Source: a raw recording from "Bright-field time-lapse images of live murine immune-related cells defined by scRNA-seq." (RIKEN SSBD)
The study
The depositors filmed single live mouse cells, then isolated each with an automated cell picker and profiled it by single-cell RNA sequencing, which gave its type. One set covers three cell lines (T cell, leukemia, hematopoietic progenitor); another covers primary CD4+ T, CD8+ T and B cells from blood.

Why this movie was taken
It is one recording of many in a collection linking label-free images to sequenced cell type, and was not chosen for any event. It shows one cell typed as T cell line; the three lines were probably imaged as a mixture (inferred from the file name). Greyscale bright field, 20x objective, one focal plane, no fluorescent marker: brightness is optical contrast and depends on focus. 30 frames, 1 min apart, 0 to 29 min. The field is 32 x 32 µm, enlarged 4x to 0.08 µm per pixel, with fixed contrast and no frames dropped or averaged. The crop appears re-centred on the cell, so travel cannot be read and nearby objects may shift because the crop moves. Any other object in view is of unknown identity. No treatment or stimulus is recorded; medium, temperature and substrate are unknown.

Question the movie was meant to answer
What do the outline, size and internal texture of this cell look like in bright field, and do they change over 29 min?

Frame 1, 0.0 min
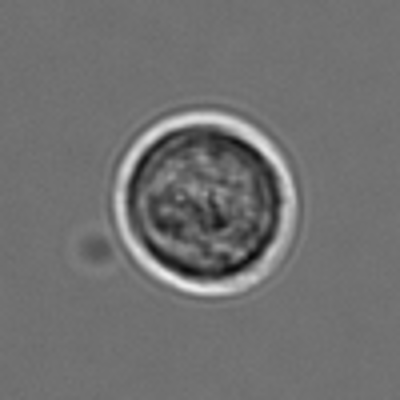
This is one living mouse cell, later typed by its RNA as a T cell line. T cells of this kind usually grow in suspension, where cortical actin and myosin under the membrane hold the cell round against its internal pressure. In other T cells, adhesion or receptor signals break that symmetry, and the cell spreads, polarises and crawls. A large nucleus normally fills most of the volume, leaving a thin shell of cytoplasm with mitochondria and vesicles. With no label and no recorded stimulus, the movie asks whether unprovoked shape, size and texture hold steady for half an hour.

At the start the cell is rounded and apparently intact: its edge is smooth and nearly circular, about 12 to 13 µm across, with no lamellipodium, uropod or large bleb. That is wider than a resting primary mouse T cell, typically 6 to 8 µm, and fits a growing line. The sharp refractive rim suggests a dense cell body still bounded by its membrane. The coarse interior probably mixes chromatin, nucleoli and organelles; a faint inner arc could be the nuclear envelope or a diffraction fringe. Roundness alone could also mean mitosis, but I see no clear metaphase plate. The small faint body beside the cell is unidentified, perhaps a vesicle or debris.

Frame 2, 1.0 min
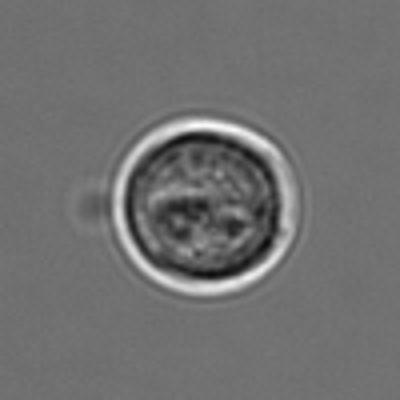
The cell keeps its rounded form, but its interior is rearranged within a minute. The coarse dark patches of the first frame are replaced by a larger cluster on one side of the midline and a separate patch on the other. Chromatin rarely reorganises this much so quickly in interphase, so I suspect that a loosely held cell rolled or shifted in depth, bringing a different optical slice into focus. Organelle movement could contribute. The patches do not fit a simple turn in the image plane.

The cortex is not perfectly uniform: the side away from the small body now has a slight shoulder and a shallow notch, while the cell is marginally flatter at constant width. Local cortical contraction or a weak bulge could do this, as could a tilted, slightly irregular cell. There is still no lamellipodium or uropod. The small body has moved around the cell's margin, so it may be tethered to a turning cell or simply drifting beside it.

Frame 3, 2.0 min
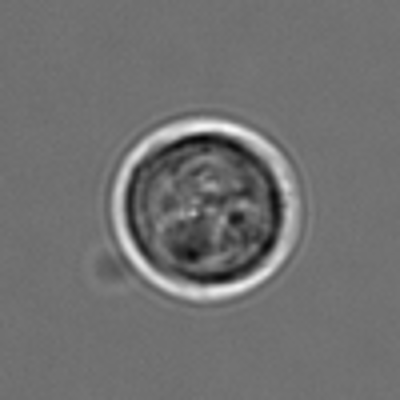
The cell appears to rock back as a loosely held body while its cortex keeps it round. The small body, the faint notch in the margin and the main dark patches have all shifted around the cell centre in the same sense, roughly 30 degrees for the small body, and this is opposite to the body's move a minute earlier. It ends a little past where it started, so this is reversal and not continued rotation. The shared shift favours tethering over independent drift, though one shared step cannot prove attachment. The fit inside is only approximate: the larger patch sits nearer the cell edge and has changed form, so some tilt, a depth shift or real organelle movement probably adds to the turn.

The outline is more nearly circular, with the shoulder gone and the notch reduced to a slight irregularity. Cortical tension could have smoothed a small bulge, but a slightly irregular cell presenting another profile would look the same. Width is unchanged, so nothing here suggests swelling, shrinkage or spreading. Convection could rock an unattached cell, so the motion need not mean active motility.

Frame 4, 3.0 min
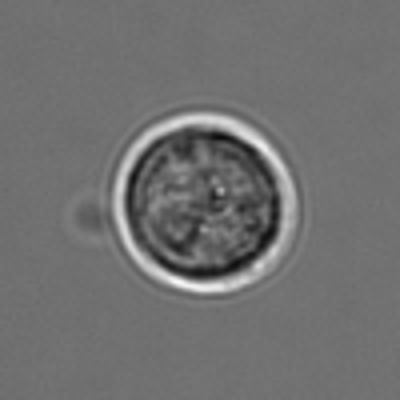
The cell probably rocks back again, as a loosely held body whose motion also includes tilt or depth change. The small body reverses and moves about 25 degrees around the margin, close to where it lay at 1.0 min, at nearly the same distance from the cell centre. That continues to fit a tether, although drift close to the membrane would look similar. A slight irregularity in the cortex shifts in the same sense, but by roughly twice the angle, so either it is a different patch of surface or the two do not turn as one rigid unit.

The interior follows in part: as a whole it matches the previous minute best after a turn of about 20 degrees in the body's sense. The match is far from complete, because the broad dark region opposite the centre shrinks to a narrower patch, the compact dark spot is no longer recognisable, and new dark material appears near the far margin. A new optical slice through nucleus and organelles explains this more easily than chromatin reorganisation, though organelles may also move. The cell's diameter is essentially unchanged and it has no protrusion, so cortical tension still dominates its shape.

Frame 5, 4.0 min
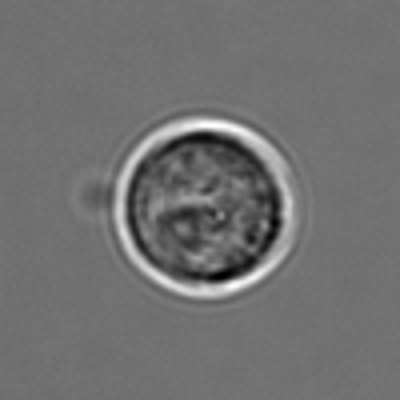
The cell has probably rocked back toward an orientation it held earlier. The broad dark band beneath a pale streak, seen at 1.0 min, is back, turned by about 15 degrees. The return of the same layout after two minutes of different views suggests that the internal architecture is stable and that orientation or focus changes what is seen. The small body covers less angle this time, about 15 degrees around the margin against 25 to 30 in the previous two minutes. It stays within about half a micrometre of its previous distance, which still fits a tether without proving one.

A compact refractile granule near the centre, perhaps a vesicle or lipid droplet, appears again about 1.5 µm away, and the dark patch nearby becomes a broader, ring-like area around a paler core. If these are the same structures, both have moved in the body's direction but by unequal angles, so tilt, focus change or organelle transport must add to any rigid turn. The ring could be a nucleolus or an organelle cluster; bright field cannot say.

The cortex holds the cell round at nearly constant diameter. The slight flattening on the side opposite the small body is too weak to count as polarisation.

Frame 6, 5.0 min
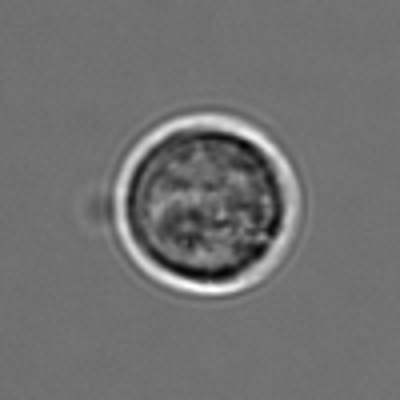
The cell turns slightly back as a coherent body, while its cortex still holds it round. The small body reverses by about 10 degrees at an unchanged distance, and the interior turns about 6 degrees the same way. The layout is unusually well preserved across this minute. The central granule and the ring-like dark area stay within about half a micrometre of their places, as so small a turn would leave structures near the centre, although the ring breaks into patches. This agreement fits a loose tether, but one small shared step cannot separate it from drift.

The clearest change lies on the side away from the body, where the dark inner margin is now interrupted beside a cluster of refractile spots. Vesicles or a small fold under the cortex might do this, as might a different focal slice. The faint shoulder has shifted around this side, with no protrusion and little change in diameter, so it does not establish polarisation.

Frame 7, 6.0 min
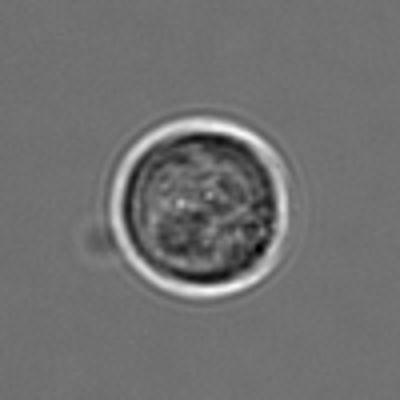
The small body keeps swinging back around the cell, but whether the cell turns with it is less clear than a minute ago. The body moves about 15 degrees further in the same reversed direction at an unchanged distance. The broad dark area inside and the interrupted stretch of inner margin appear to shift that way too, yet the interior as a whole has changed too much to confirm a shared turn. Tilt probably accounts for the poor match, so this step neither strengthens nor excludes a tether. The cortex still holds the cell round.

Two compact refractile granules now stand out near the centre, and neither sits where simple rotation would carry the earlier granule. Vesicles or lipid droplets coming into focus as the cell tilts would explain them; organelle transport could also contribute. The half-micrometre loss of width probably reflects the shoulder turning away from that side, since the perpendicular diameter is nearly unchanged, so I would not infer shrinkage.

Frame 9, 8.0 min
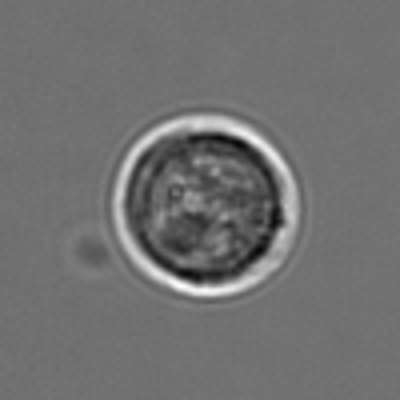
The cell rocks in the image plane and returns, while its surface on the side away from the small body becomes less uniform. The interior turns about 10 degrees by 7 min and about 12 degrees back by 8 min, so the broad dark area ends nearly in place. On that side the rim widens over both minutes into a pale crescent outside the dark inner margin, with a dark projection at one end, and the outline broadens by roughly half a micrometre. Membrane lifting from the actin cortex into a low, organelle-poor bleb would do this, and so would the earlier shoulder tilting back into profile. No lamellipodium or uropod forms.

The small body moves outward by about 1 to 1.5 µm and now stands clear of the rim. Its angle shifts by less than 10 degrees, each minute against the turn of the interior, so it does not share the cell's rocking. A firm tether to the turning surface is therefore less likely; drift beside the cell or a slack thread would fit. The two bright granules are no longer recognisable and an inner arc appears nearer the body's side. A tilt or focus shift probably exposes it, as nuclear edge or fringe.

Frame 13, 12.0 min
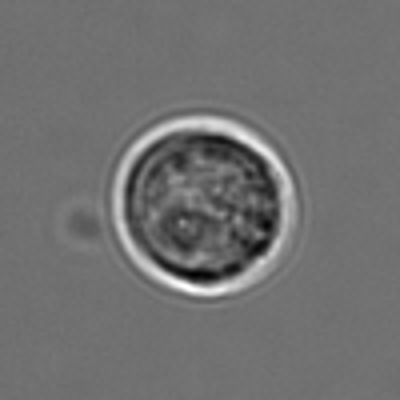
The cell's cortex mostly restores an even rim on the side away from the small body. The pale crescent turns grainy at 9 min and then narrows, and the dark projection at its end is gone by 10 min. A low bleb being drawn back by new actin and myosin would do this; so would an irregular surface tilting out of profile. The remaining slight flattening and corner there are not polarisation, and overall width is nearly unchanged.

Beneath that surface, dark granules become distinct by 11 min, then merge into coarser patches. Vesicles or mitochondria in a thicker, off-centre pocket of cytoplasm could explain them, with focus affecting how dark they look. The interior as a whole keeps rocking, about 14 degrees one way by 9 min and nearly 20 degrees back between 10 and 11 min. A bright granule in the broad dark area persists from 10 min but moves about 1 µm between 11 and 12 min, opposite in sense to the small body, while the rest of the interior hardly turns. Local transport or tilt must therefore add to any rigid rotation.

The body moves unevenly, about 12 degrees overall, without following the rocking. Its distance fluctuates without increasing, so it is not simply drifting away; a loose tether or weak adhesion remains plausible.

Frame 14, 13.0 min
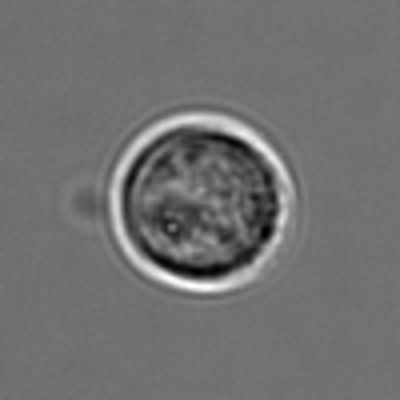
The cell probably resumes a slow roll as a loosely held body. The small body advances about 8 degrees around the margin, and two dark patches under the cortex on the far side of the cell centre from the granule shift roughly 10 to 20 degrees in the same sense. The slight corner opposite the body seems to move likewise. The body is also about half a micrometre closer, within its earlier fluctuation, so a loose tether remains plausible.

The bright granule does not share the turn: it moves about 0.8 µm outward from the cell centre and sharpens inside a dark ring. Tilt could carry a vesicle or lipid droplet outward and into focus; motor-driven transport is also possible, but one granule cannot separate them.

Opposite the body, the dark granules now lie in a narrower band beneath the cortex, and the inner margin is less broken, probably a new focal slice. Diameter holds and no protrusion forms.

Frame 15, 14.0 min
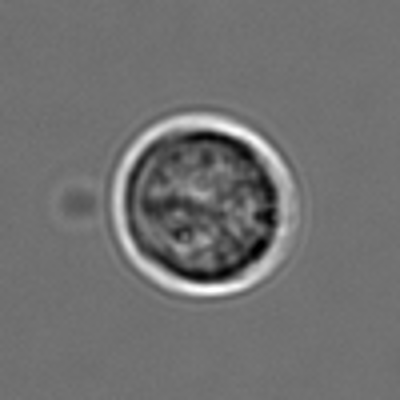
The cell probably turns in the image plane again and comes back to an orientation it held earlier, while its cortex keeps it round. Most of the interior matches the previous minute after a turn of about 12 degrees. It now shows the dark band beneath a pale streak seen at 1 and 4 min, about 20 degrees on from its 4 min position. Chromatin or organelles that had been reshuffled would hardly rebuild the same pattern, so this recurrence favours a stable interior seen from changing angles. The small body scarcely changes its angle and so does not share the turn. It moves nearly 1 µm outward and blurs; drift or a slack tether still fits.

The granule in its dark ring is an exception. It shifts about 1 µm away from the body's side, against the in-plane turn, and dims, as expected if a vesicle leaves focus. Tilt or local motor transport could move it.

Opposite the body, the dark granular band gives way to a few black patches, one projecting inward, with a widened pale rim outside. This resembles the crescent of 8.0 min, so either a weak bleb has recurred or the same uneven surface has tilted back into profile. Cell diameter is essentially unchanged.

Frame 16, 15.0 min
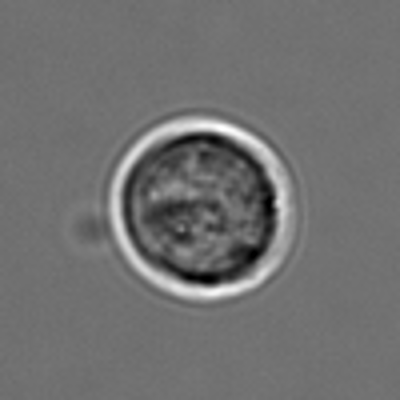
The cell holds its orientation this minute while the small body moves by itself. The body swings back about 10 degrees and returns almost 1 µm toward the margin, but the interior as a whole stays within a few degrees of its previous position. The layout of dark band and pale streak persists and closely resembles that of 1 min. The slight slant of the dark band in the body's sense is therefore local, perhaps a small tilt. The body evidently does not move with the cell's interior here. Its return toward the margin fits a slack tether or weak adhesion better than steady release, but drifting beside the cell remains possible.

Opposite the body, the black inward projection is gone and the black patch further along that cortex stays at nearly the same angle and broadens inward. The granule, if it is the same one, lies about 0.7 µm nearer the centre as a sharper point. Tilt with refocusing could explain these changes, as could local organelle transport.

The pale rim persists with a slight corner, so a weak bleb or uneven surface remains unresolved. The cortex keeps the cell round at essentially unchanged diameter, without spreading or protrusion.

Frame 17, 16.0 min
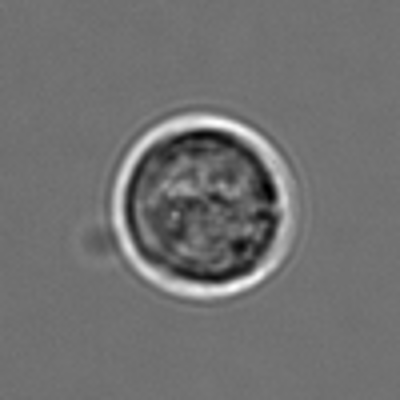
The cell again keeps its in-plane orientation while the small body moves about 10 degrees further back around the margin, at a similar distance. The dark patch under the opposite cortex shifts by a few degrees in the same sense, but the interior as a whole stays within about 4 degrees. Over these two minutes the body has travelled about 20 degrees past a nearly stationary interior. That weakens a firm tether, though a loose thread or sliding contact would still allow it. The cortex holds the cell round.

Two structures do move. The other black patch on that side becomes compact and sits nearly 1 µm farther inward, and the bright granule, if it is the same one, shifts about 1 µm opposite in sense to the body. Tilt could move both, but organelle transport remains possible.

The clearest change is opposite the body, where the dark inner margin now breaks beside a new dark wedge pointing inward, with granular material just within. A small membrane fold, the neck of a weak bleb or organelles in a new focal slice could do this. The broad dark band inside also splits into patches, which fits tilt or refocusing. Diameter is essentially unchanged, without protrusion.

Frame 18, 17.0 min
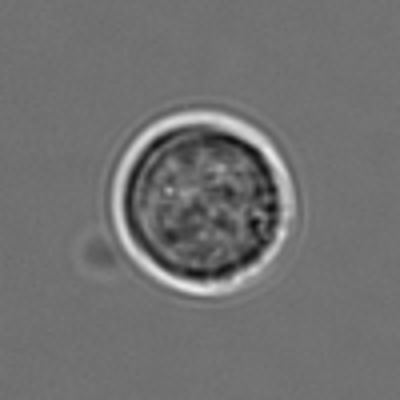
The cell probably makes a larger turn this minute, about 20 degrees, mainly in the image plane, while its cortex keeps it round. Both the central and the outer interior fit that turn better than a uniform shift, and the black patch on the side opposite the small body is carried round by a similar angle. The fit is loose, so tilt probably adds to it. The bright granule, if it is the same one, moves about 1.5 µm against the turn, which calls for tilt, transport or a mistaken identity. The small body moves only about 8 degrees, in the same sense and near the margin, so it shares the direction but less than half the angle; a loose tether is neither strengthened nor excluded.

Opposite the body, the dark wedge gives way to a tight cluster of black and pale granules under the cortex, probably vesicles or mitochondria. The neighbouring rim becomes thin and finely scalloped. Small membrane folds or tiny blebs could cause this, so the surface may be locally rough, but diameter is essentially unchanged and no protrusion forms.

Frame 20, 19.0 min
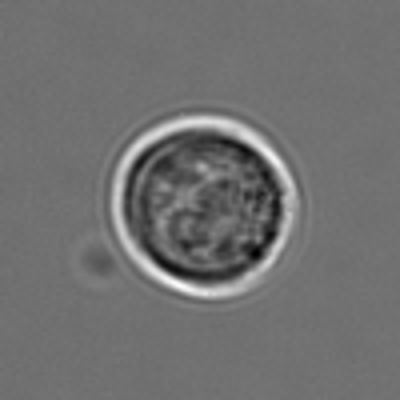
The cell keeps turning in the same sense, by nearly 30 degrees over these two minutes, while its cortex keeps it round. The small body does not take part: it swings about 10 degrees the other way by 18 min and back by 19 min, at a similar distance, ending where it began. During that return a black patch under the opposite cortex and a dark projection at the rim shift by roughly 8 and 13 degrees in the body's sense. The net turn of the interior past a stationary body argues against a firm tether.

At 18 min the rim opposite the body again shows a pale crescent ending in that projection, as at 8.0 min; by 19 min both have shrunk. A bleb re-forming at a weak spot in the cortex could explain this. However, the interior at 18 min also repeats the view of 9 min, turned by only about 10 degrees, so one persistently uneven region returning to profile now seems likelier.

Inside, a smooth zone about 2 µm wide appears on the body's side, then narrows to a thin arc, and the bright granule is lost. Changing focus through cytoplasm and nuclear edge probably contributes. Granules, probably vesicles or mitochondria, remain concentrated under the opposite cortex, so the cytoplasm may be asymmetric despite the nearly unchanged diameter.

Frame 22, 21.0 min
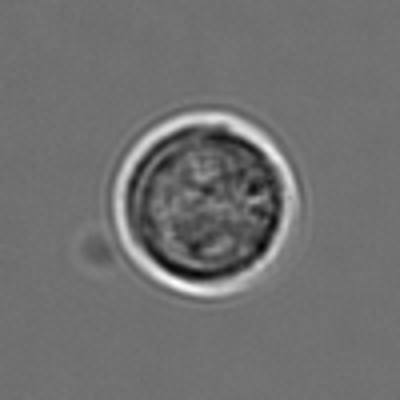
The cell turns more slowly, and its interior settles enough for individual structures to be followed, while cortical tension keeps it round. The interior moves about 10 degrees in two minutes, still in the sense of the preceding turn, whereas the small body shifts up to about 5 degrees the other way at a similar distance. The dark patch under the opposite cortex does not follow the body either and merges into the inner margin, so this step adds no support for a tether.

The fine granules opposite the body appear at 20 min as two coarser groups, which stay nearly in place and by 21 min are compact dark patches with a pale streak between them. Vesicles or mitochondria may be clustering there, but a shift to another focal slice or a tilt explains so abrupt a regrouping more easily. A dark bar near the centre also holds its place between 20 and 21 min, though the bright granule beside it fades, probably leaving focus.

A small step at the inner rim, about a quarter-turn from these groups, sharpens by 21 min. A membrane fold or shallow cortical dent could cause it. The thin arc on the body's side persists, fitting either nuclear edge or fringe. Diameter is essentially unchanged, without protrusion.

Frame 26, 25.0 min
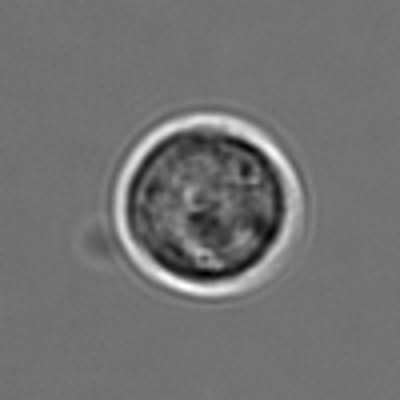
The cell turns steadily in the image plane, about 28 degrees over these four minutes, while its cortex holds it round. It continues the turn that began by 17 min, now roughly 75 degrees in total. A compact dark patch under the opposite cortex, if it is one structure, is carried about 25 degrees with it. Its jump inward at 24 min needs some tilt, refocusing or vesicle transport as well. The small body does not share the turn: it rocks within about 7 degrees and ends near where it began, so a firm tether to the turning part of the cell is unlikely. Passive rolling of an unattached cell would do this; the nucleus and cytoplasm could instead rotate inside a stationary cortex, as actomyosin drives in isolated adherent epithelial cells (PMC12387757).

A black wedge appears beside the patch at 24 min and softens by 25 min, while the thin arc on the body's side fades. That arc kept to the same side throughout the turn, which favours an optical fringe over a nuclear edge. A dark area near the centre persists from 23 min and broadens, perhaps nucleolus or dense chromatin.

The pale crescent opposite the body returns by 22 min and remains, with the cell widening there by about 0.3 µm. In other cells, blebs usually retract within a minute or two (PMC4632591), so a single bleb is unlikely. A fixed bump on a turning surface should have been carried round, so repeated weak blebbing, a surface that does not turn with the interior, or oblique light remain possible. The inner step is lost at 22 min, so it was probably not a stable fold.

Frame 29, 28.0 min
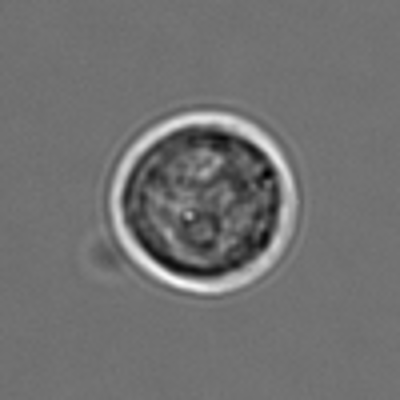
The cell goes on moving in place, with tilt as well as turning, while its cortex keeps it round. The small body moves about 10 degrees by 28 min at a similar distance. The compact dark patch under the opposite cortex, probably one structure throughout, stretches into a bar at 26 min, becomes compact again, then moves about 1 µm outward to the inner margin by 28 min. It shifts against the body's sense and partly undoes the turn of the preceding minutes, so rigid in-plane turning cannot explain both. Tilt toward the edge fits, though vesicle transport could contribute.

The pale crescent narrows by 27 min and only partly recovers. A weak bleb, an uneven surface changing its profile and oblique light all remain possible. The thin arc on the body's side returns, consistent with a changing focal slice or a fringe.

Near the centre, the dark area breaks up, then appears as a ring about 2.5 µm wide beside a bright granule, resembling the 4.0 min arrangement. A nucleolus or organelle cluster beside a lipid droplet or vesicle is plausible, but its identity with the earlier ring is unproven. No protrusion or spreading appears.

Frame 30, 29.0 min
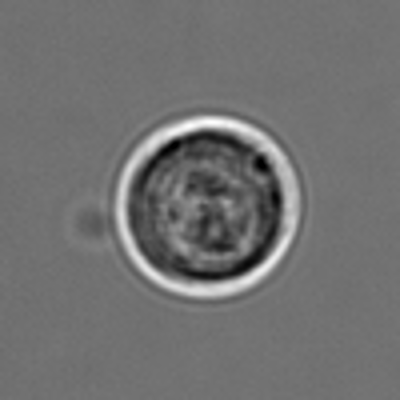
The cell ends the recording still rolling or tilting in place, with cortical tension keeping it round. The small body advances about 20 degrees, its largest step for many minutes, and sits roughly half a micrometre farther out. The compact dark patch under the opposite cortex, if it is the same one, shifts about 15 degrees in the other sense. A second patch nearby lies where a turn shared with the body would have carried the first, so identity is ambiguous and a tether remains unproven.

The bright granule and the ring vanish, and the nuclear region becomes faintly concentric with scattered dark patches. Loss of so much structure in one minute fits a new focal slice better than chromatin or organelle rearrangement; the concentric pattern is probably partly diffraction.

The surface opposite the body keeps a slightly widened, grainy rim. Over 29 minutes this T cell line cell shows stable size and a nearly round outline, without spreading, sustained polarisation or division. Its changing texture probably reflects orientation and focus more than altered cell state.

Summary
This T cell line cell stayed a rounded, apparently unspread cell for 29 minutes. Cortical actomyosin under the membrane probably balanced internal pressure, as it does in other suspended T cells. The body of the cell stayed about 12 to 13 µm across, steady to within about 1%, without lamellipodium, uropod, spreading or division.

The interior changed its look almost every minute, but the same layouts came back. The dark band under a pale streak of 1 min recurred at 4, 14 and 15 min, and the view at 18 min repeated that at 9 min. This points to a fairly stable architecture seen from changing angles more than to remodelling. Until about 16 min the cell mostly rocked by 10 to 20 degrees and returned. From 16 to 25 min its interior turned about 75 degrees in one sense, then partly back by 28 min. The small body beside the cell swung back and forth within about 40 degrees and did not share the long turn.

Opposite the body, the rim was uneven, with a pale crescent clearest at 8 to 9, 14 to 16, 18 and 22 to 25 min. Dark granules lay beneath it, especially from 11 to 21 min, and were probably carried round with the interior. By 29 min one compact patch dominated that side.

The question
The outline is nearly circular, the size is steady, and the interior is a coarse mixture of dark patches, pale areas and occasional refractile granules. The movie answers the outline and size part clearly for this one cell: its diameter shows no trend, and its longest and shortest widths differ by at most about 6%.

It answers the texture part only partly. Texture changes plainly, from coarse patches at 0 min to a ringed granule at 13 min, fine granules at 19 min and a faintly concentric centre at 29 min. The recurring layouts, and a refractive rim whose contrast hardly changes, argue that orientation contributes more than large focus shifts or reorganisation. Single granules moved independently at times, so local transport is not excluded. One cell cannot show which features distinguish this type. Three other recorded cells of the same line were less regular, with scalloped edges, lobes or blebs, so smooth roundness is not a reliable mark of it.

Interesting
1. A cluster of granules under one stretch of cortex seems to keep its place in the cell while the interior turns from 16 to 25 min. A mitochondrial or vesicle pocket beside an off-centre nucleus could mean latent polarity without spreading. Confidence is moderate, because the cluster changes form and its identity between 17 and 20 min is uncertain. Labelling nucleus, mitochondria and centrosome in confocal stacks would test it.

2. The interior turned about 75 degrees while the small body and the pale crescent stayed on their sides. Either the whole cell rolls freely past an unattached body, or nucleus and cytoplasm rotate inside a stationary cortex, as described in isolated adherent epithelial cells (PMC12387757). Passive rolling is the simpler reading. Surface beads together with a nuclear label would separate them.

3. The uneven rim recurs on that side. Its return at 18 min with the 9 min interior view fits a fixed irregularity; its persistence through the later turn does not, and favours repeated weak blebbing or oblique light. A membrane and F-actin reporter, with myosin inhibition, would test it: blebs should separate from actin and diminish when myosin is blocked.

4. The small body stays beside the cell while its distance fluctuates by about a micrometre. A vesicle or debris held by a slack thread or weak adhesion is plausible, but a firm tether is unlikely because it does not follow the turning interior. Crop re-centring hides shared drift. Membrane dye, gentle flow and uncropped tracking would show whether body and cell move together.

